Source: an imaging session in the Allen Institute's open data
# One picture, several answers: how timing, gaze and running divide up a mouse's visual cortex

A picture that a mouse has known for 28 sessions might be expected to call up one settled set of cortical neurons. In this mouse it called up several. One set fired when the picture appeared, and a largely different set fired when it vanished. Both changed their membership when the animal ran, partly for a simple reason: while she ran, she held her eye about five degrees to one side. When she sat still, fewer cells responded strongly, and the flashes left the visual areas ringing together at three to four cycles per second.

These effects could be compared because the mouse divided her hour into five long, clean stretches: rest, run, rest, run, rest. The same cells saw the same pictures in each.

## The circuit and the experiment

Excitatory neurons in the upper layers of visual cortex combine input from the thalamus and neighbouring cells, and pass the result to other cortical areas. Here 378 of them were followed with the calcium indicator GCaMP6f, about 11 times a second, in a 202-day-old female. There were 136 in primary visual cortex (V1), 102 in the lateral area LM, 129 in the anterolateral area AL and 11 in the anteromedial area AM. The upper planes lay about 175 µm deep, in layer 2/3. The deeper planes lay about 275 µm deep, probably near the border with layer 4. AM had only a deeper plane.

The mouse had been trained to lick when a repeating picture changed. This was her first passive session, with no rewards to earn. Eight familiar natural pictures were shown for an hour, in 250 ms flashes separated by 500 ms of grey. The picture changed 354 times, and 195 flashes were omitted. Five minutes of grey came before and after, and ten showings of a 30-second film ended the session.

Below, "activity" means the summed size of a cell's calcium events, a rough stand-in for bursts of spikes. "Neuropil" is the mesh of axons and dendrites between the cells, whose glow reports the pooled local activity.

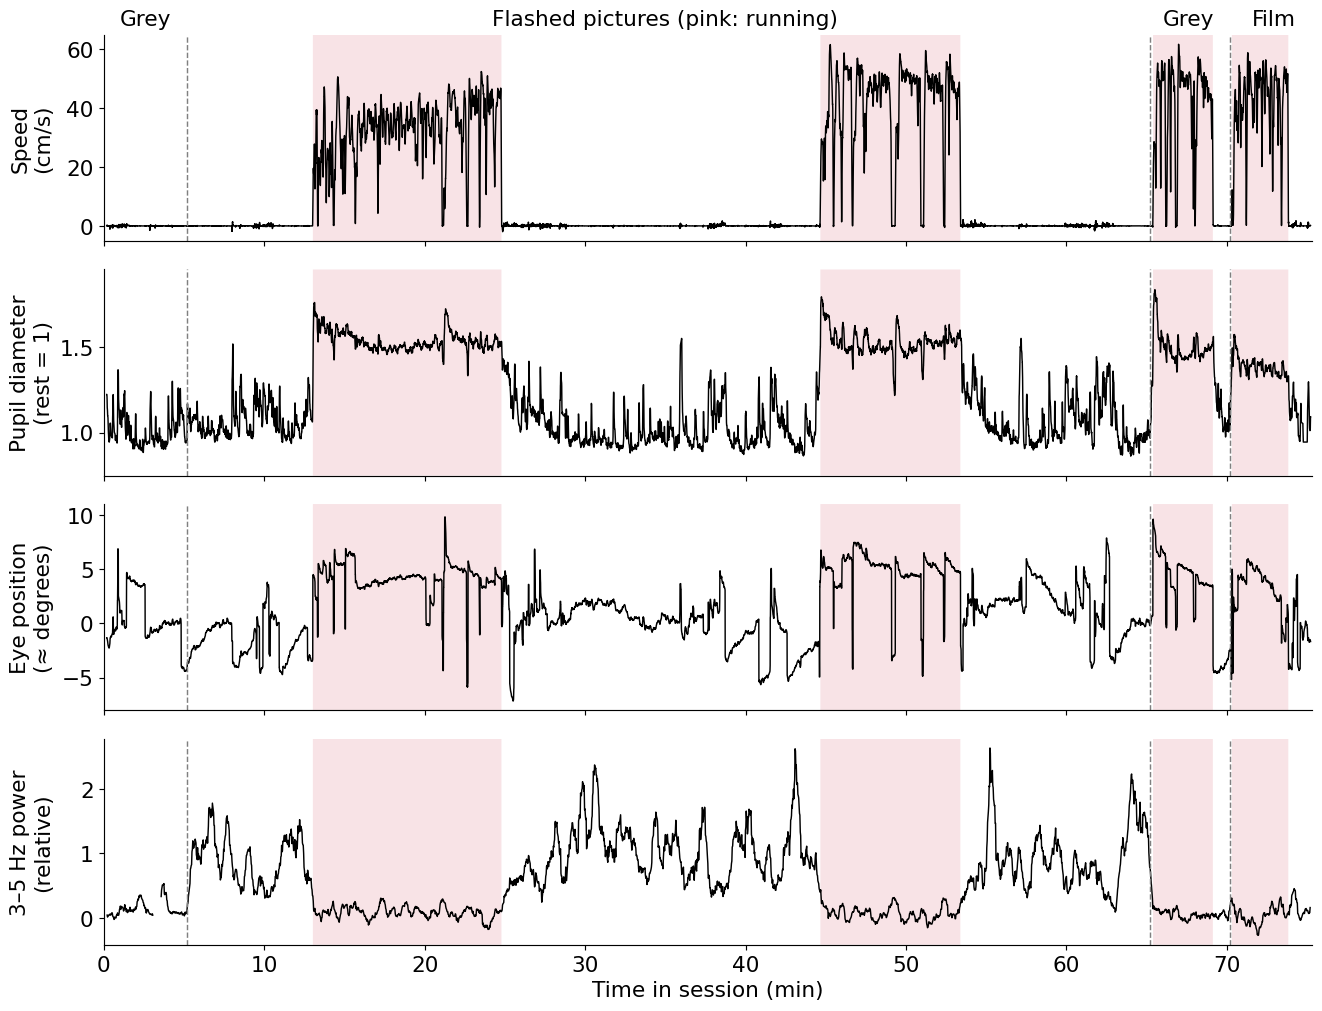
During the flashes the mouse ran in two bouts of about 12 and 9 minutes, at a median 39 cm/s. Her pupil was then 1.5 times its resting diameter. She saw 1,488 flashes while running and 2,671 while still. The bottom trace shows the cortical rhythm described in the fourth finding. Because each state came back after the other, effects of state can be told apart from slow drift.

## 1. Largely separate cells report a picture's arrival and its departure

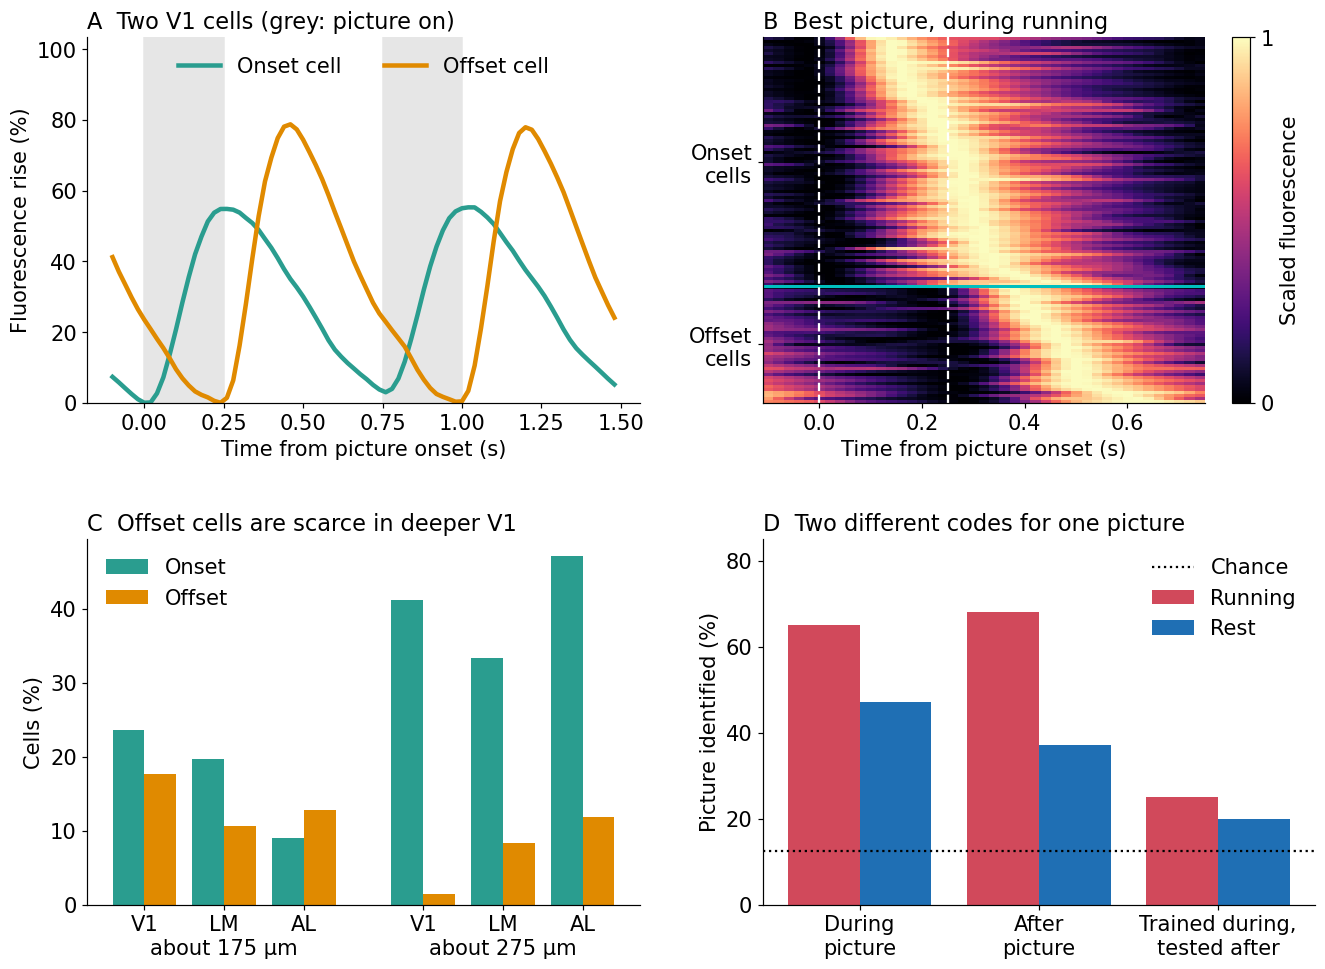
In 102 cells, fluorescence rose reliably while a picture was on the screen. In 39 it rose after the picture had gone. Only a handful were in both groups, not far below the ten expected by chance, although a cell answering both edges of the same picture would be hard to detect. During running, onset cells reached half their response a median 120 ms after the picture appeared. Offset cells did so 110 ms after it disappeared. Summed activity in the upper planes came in two waves about 250 ms apart, the length of the flash. This suggests that the disappearance is the trigger, but with only one flash duration a very late onset response cannot be ruled out.

Offset cells did not simply signal "grey again". Of the 39, 31 responded to just one of the eight pictures. Their response was present from the first flash of that picture and absent when the flash was omitted. As a result, during running the cortex said as much about a picture just after it vanished as while it was there. Activity from a single flash identified the picture 65% of the time while it was visible and 68% of the time just afterwards, against 12.5% by chance. At rest the scores were 47% and 37%. The two codes were different: during running, a readout trained on the first period scored only 25% on the second.

The balance depended on depth. The upper planes held 36 onset and 29 offset cells, and the deeper planes of the same three areas held 64 and 10. Onset cells were more common at depth in all three areas, but offset cells favoured the upper plane only in V1, with 12 among 68 above and one among 68 below. In LM and AL they made up about a tenth of the cells at either depth. Under a harsher correction for neuropil glow, the offset count barely moved (36), while the onset count fell to 64, with the largest loss in deeper V1. The exact ratio is therefore uncertain.

The likely mechanism is ordinary. When a picture gives way to grey, its dark patches brighten and its bright patches darken, so the retina receives something like a brief negative. A cell tuned to that reversed pattern would be both selective and late. Rebound from picture-specific inhibition would give the same result. Neither idea explains why deeper V1 had so few offset cells, a contrast that rests on one pair of planes.

## 2. Running amplifies responses, most clearly in deeper V1

In all, 205 cells (54%) distinguished among the pictures in at least one state. Their summed response to their preferred pictures was 1.7 times larger during running. Of these cells, 93 responded reliably more and 24 reliably less. Total activity across all cells rose by only 19%, so running mainly concentrated activity on particular pictures and moments. Identification of the picture from one whole flash improved from 58% at rest to 82%.

The gain was very uneven. It was 1.7 to 2.1 in the three upper planes, about fivefold in deeper V1, and only 1.1 in deeper AL. Of the 29 selective cells in deeper V1, 20 were enhanced and none was suppressed. Their response rose in both running bouts and fell back in each rest. They started from near silence, however, and even during running responded less than cells in the upper planes. Deeper LM also gained strongly in calcium events (4.4-fold), but much less in the plain rise of fluorescence (1.7-fold), so that result is weaker. Offset cells gained more than onset cells, about 2.7-fold against 1.5 to 1.9-fold depending on the measure.

Movement of the brain is an unlikely explanation, because the cells' baseline brightness typically differed by only about 1% between states. Other work has found that running raises activity in V1 but can lower it in anterior higher areas, while improving coding throughout (Christensen and Pillow, 2022). In this mouse only the deeper planes fit that gradient. The strong effect in deeper V1 may reflect greater thalamic drive during arousal, acting on cells that sit just below bursting threshold at rest. That is a guess, and each area and depth is represented by a single field of view.

## 3. A small shift of the eye changes which cells respond

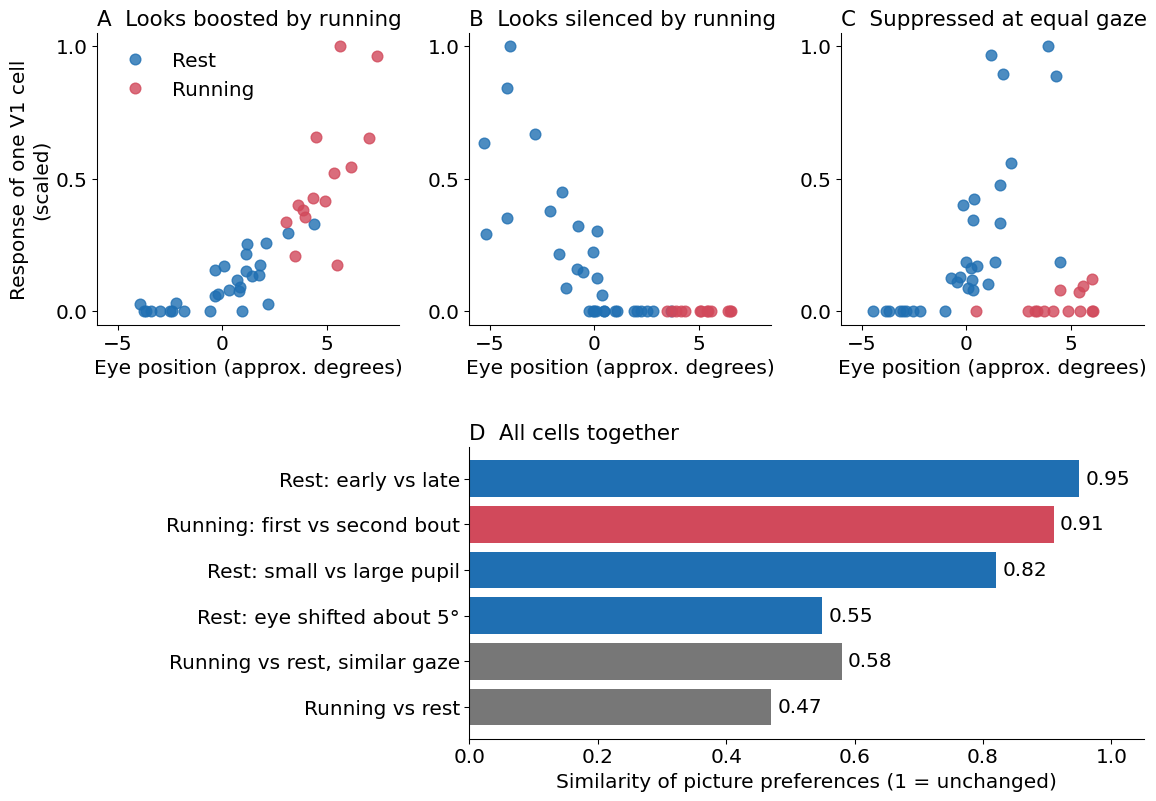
Running did more than scale the responses. The pattern of which cells prefer which pictures can be compared between two conditions, on a scale where 1 means unchanged once noise is allowed for. Early and late rest scored 0.95, and the two running bouts 0.91, so the code was stable over the hour. Running against rest scored only 0.47.

The eye supplies part of the explanation. During running it sat roughly 5° to one side of its typical resting position, an angle estimated from the size of the eye without calibration. It jumped back at 21 of 24 stops. It also wandered over about 8° while the mouse sat still, which provides a natural control, although it reached the running position on only about 6% of resting flashes. At rest alone, with pupil size nearly equal, a shift of about 5° lowered the similarity to 0.55. Small against large resting pupils lowered it only to 0.82.

Single cells show the effect directly. In panels A to C, each dot is one series of flashes of a cell's preferred picture. The first cell looks strongly boosted by running, and the second looks silenced. In both, the running responses simply continue the dependence on eye position already present at rest. Among 78 selective cells that were regularly active at rest, 13 clearly depended on eye position after allowing for pupil size and elapsed time. In 11 of those 13, the resting dependence predicted the direction of the apparent running effect.

The sideways shift is not the whole story. The third cell responded well at rest when the eye was turned the same way, yet was nearly silent during running. With horizontal position matched to within about 1.5°, running and rest still scored only 0.58, or 0.7 to 0.8 when the strongest responses were given more weight. The running eye also sat nearly 2° away vertically, with its lids about 20% wider, so the remaining difference need not all come from brain state. The amplification is harder to blame on gaze. It remained 1.3 to 1.6-fold at matched positions, and shifting the eye at rest left the summed response unchanged.

The probable mechanism for the gaze effect is that a small rotation slides different edges and patches into each receptive field. A cell that fires only for a close match then switches on or off. Long familiarity had not made these cells tolerant of such shifts, even in AL, where 15 of 44 tested cells showed at least a weak dependence on gaze.

## 4. At rest, flashes set the visual areas ringing

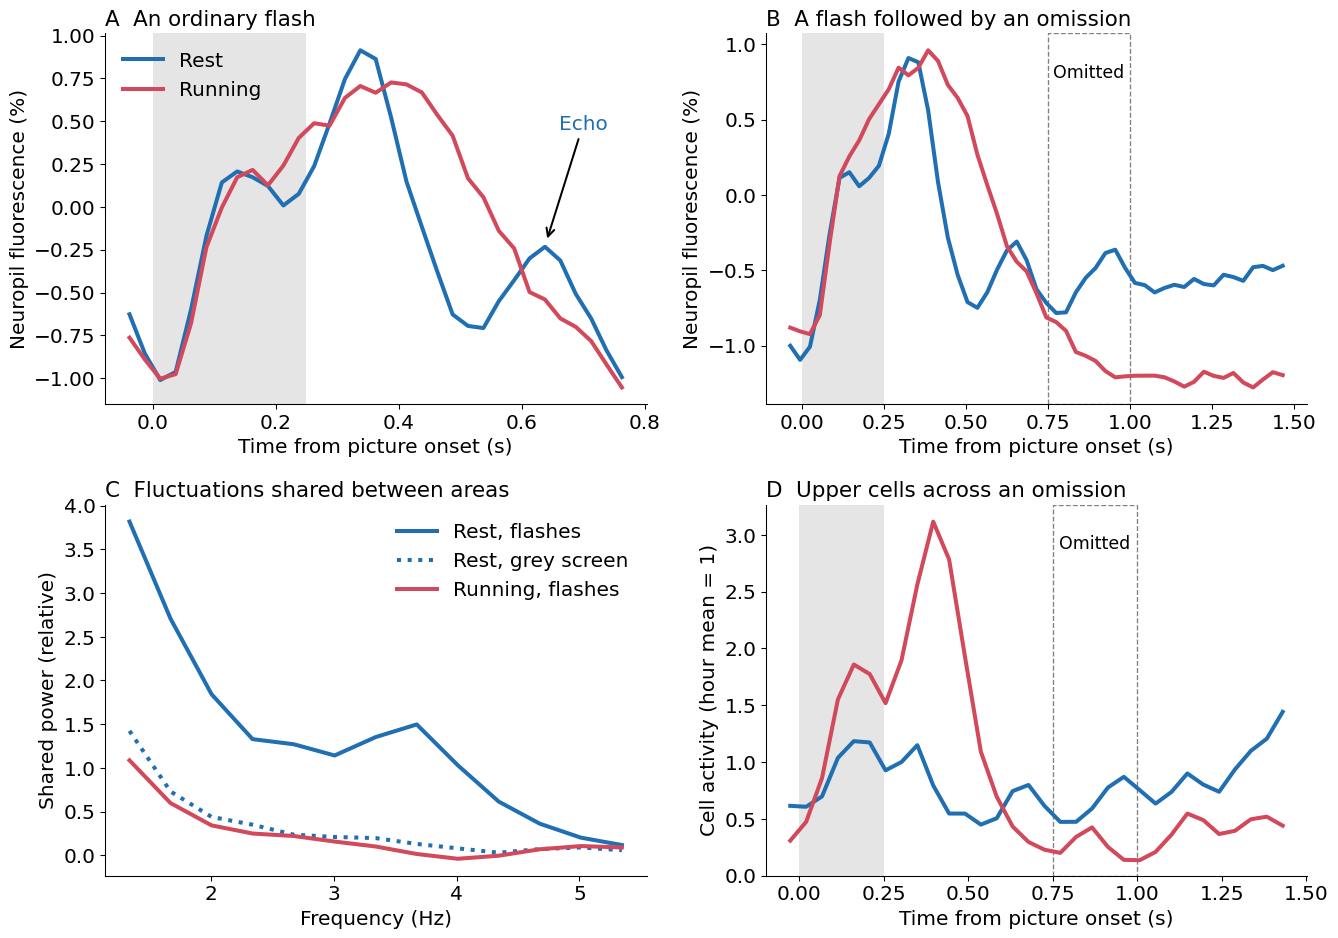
The first rise of the average neuropil signal after a flash was almost identical in the two states. What followed was not. During running the signal formed one broad hump and decayed smoothly. At rest it peaked sharply about 0.33 s after picture onset, just after the picture vanished, then fell, and rebounded at 0.64 s with nothing on the screen. This echo was about a fifth the size of the full response. It appeared in V1, LM and AL at both depths, in all three rest periods, and for seven of the eight pictures.

When the next flash was omitted, one further peak followed at about 0.95 s. That spacing of about 0.31 s does not match the 0.75 s rhythm of the flashes, so the ringing appears to run at the circuit's own pace. Fluctuations that varied from flash to flash had a similar frequency, peaking near 3.7 Hz, and were shared between areas.

The rhythm was strong only with both stillness and stimulation. Shared power at 3–5 Hz was roughly ten times greater at rest than during running, whereas slower fluctuations were three to four times greater. At rest, 3–5 Hz power was about eight times greater during flashes than on a steady grey screen, and about twice as great with a small pupil as with a large one. It collapsed within three seconds of the last flash, before the mouse ran. Sideways movement of the brain showed no matching echo. Cell bodies took part only weakly, so the rhythm may lie mostly in axons and dendrites, or in spikes too sparse to detect cell by cell.

Rest may also tie the most active cells together. Across all pairs, flash-to-flash fluctuations were almost independent in both states, with correlations near 0.005. Among the two dozen or so cells that were regularly active for a shared picture in both states, the correlation was about 0.1 at rest and 0.03 to 0.06 during running, a difference at the limit of what so few cells can show. Resting pairs in different areas were about as coupled as pairs within an area, which would fit a widespread common input.

A 3–6 Hz rhythm is known in V1 of immobile mice and has been likened to the primate alpha rhythm (Senzai and colleagues, 2019). Familiar stimuli evoke similar oscillations (Gao and colleagues, 2021), and locomotion damps oscillatory population responses (Horrocks and colleagues, 2024). A loop between thalamus and cortex, which rebounds after inhibition when arousal is low, is a plausible source. With no unfamiliar pictures for comparison, this session cannot show whether learning contributed.

## 5. Picture changes still stand out when they no longer matter

A new picture evoked 1.8 times the activity of the preceding flash during running, and 1.6 times at rest. The mouse showed little sign of caring. Her running speed did not change reliably, and her pupil widened by 1% or less on average. The enhancement therefore needs neither reward nor an overt reaction.

Onset and offset cells tired differently. During running, onset cells gave 2.6 times their steady response to the first flash of their picture and only 1.2 times to the second. Offset cells declined more gradually, giving 1.7, 1.6 and 1.3 times over the first three flashes. A single omitted flash restored onset responses to about 1.5 times their steady level. Its effect on offset cells was too uncertain to compare.

Recovery after a mere pause suggests that at least part of the change signal is release from adaptation, perhaps at depressing synapses. The different time courses suggest that onset and offset cells draw on partly separate inputs, although the offset estimate rests on only 34 cells.

## 6. A missing picture leaves a deep gap during running and a shallow one at rest

During running, activity in the upper planes over the 0.75 s of an omitted flash and its grey gap fell to 25% of its level on the preceding flash (panel D above). At rest the total stayed at 105%, but this hid two opposite changes. While the picture should have been on the screen, activity dipped to about 70% of its usual level. Background activity then built up as the grey continued, reaching about 1.75 times its usual level in the last 0.3 s. Summed activity in the upper layer thus distinguished picture from no picture far more sharply when the mouse ran. The deeper planes showed little drop in either state.

Only nine cells, about 2%, reliably increased their fluorescence during omissions. Seven did so during running, six of them in the deeper planes, and three did so at rest, with one cell in both groups. Six of the nine were already climbing at the end of ordinary grey gaps. An arriving picture cut the climb short, and an omission let it continue.

This looks more like release from picture-driven inhibition than a signal of surprise. Similar ramps are known in VIP inhibitory neurons in this task (Garrett and colleagues, 2020), and in electrical recordings from visual cortex (Nitzan and Buzsáki, 2025). The resting neuropil peak at 0.95 s could easily be mistaken for a response to the missing picture, but it falls where the next beat of the ringing is due.

## 7. Many cells that ignore the familiar pictures respond to a film

A total of 150 cells showed neither picture selectivity nor an onset or offset response. Many were far from unresponsive. The film drove 69 of them (46%) at repeatable moments, the same proportion as among the 228 picture-driven cells. Altogether, 79% of the recorded neurons responded to something.

Comparing running with running, the film evoked 2.1 times as much activity as the flashes overall, and 3.8 times as much in the cells that had ignored the pictures. Its first showing evoked 1.7 times the activity of later ones. Running did not raise mean activity during the film, although that comparison rests on only 69 seconds of stillness.

The simplest reading is that eight still pictures sample very little of what these cells can detect, whereas a film offers motion and many more patterns. Suppression of overlearned pictures may add to the difference, but cannot be separated from it here.

The changes of block also seemed to rouse the animal in a way that individual picture changes did not. After nearly twelve minutes without running, she started about 12 seconds after the flashes ended, and her pupil widened by about 80%. She stopped later in the grey period and started again about six seconds into the film. These are two single events, but they suggest that she was still monitoring the screen while she rested.

## What this adds up to

In this one mouse, the response to a familiar picture was stable over an hour, provided that the phase of the flash, the position of the eye and the state of the animal were the same. The picture's departure recruited a substantially different set of cells, and so did a small shift of the eye. Running gave strong responses against a quiet background in the upper layer, including a second report of each picture as it vanished. Rest gave weaker responses, accompanied by a rhythm shared across areas. Running, high arousal and a wide-open eye came together here, so their separate contributions remain unknown, and the mechanisms offered are interpretations that this recording did not test.

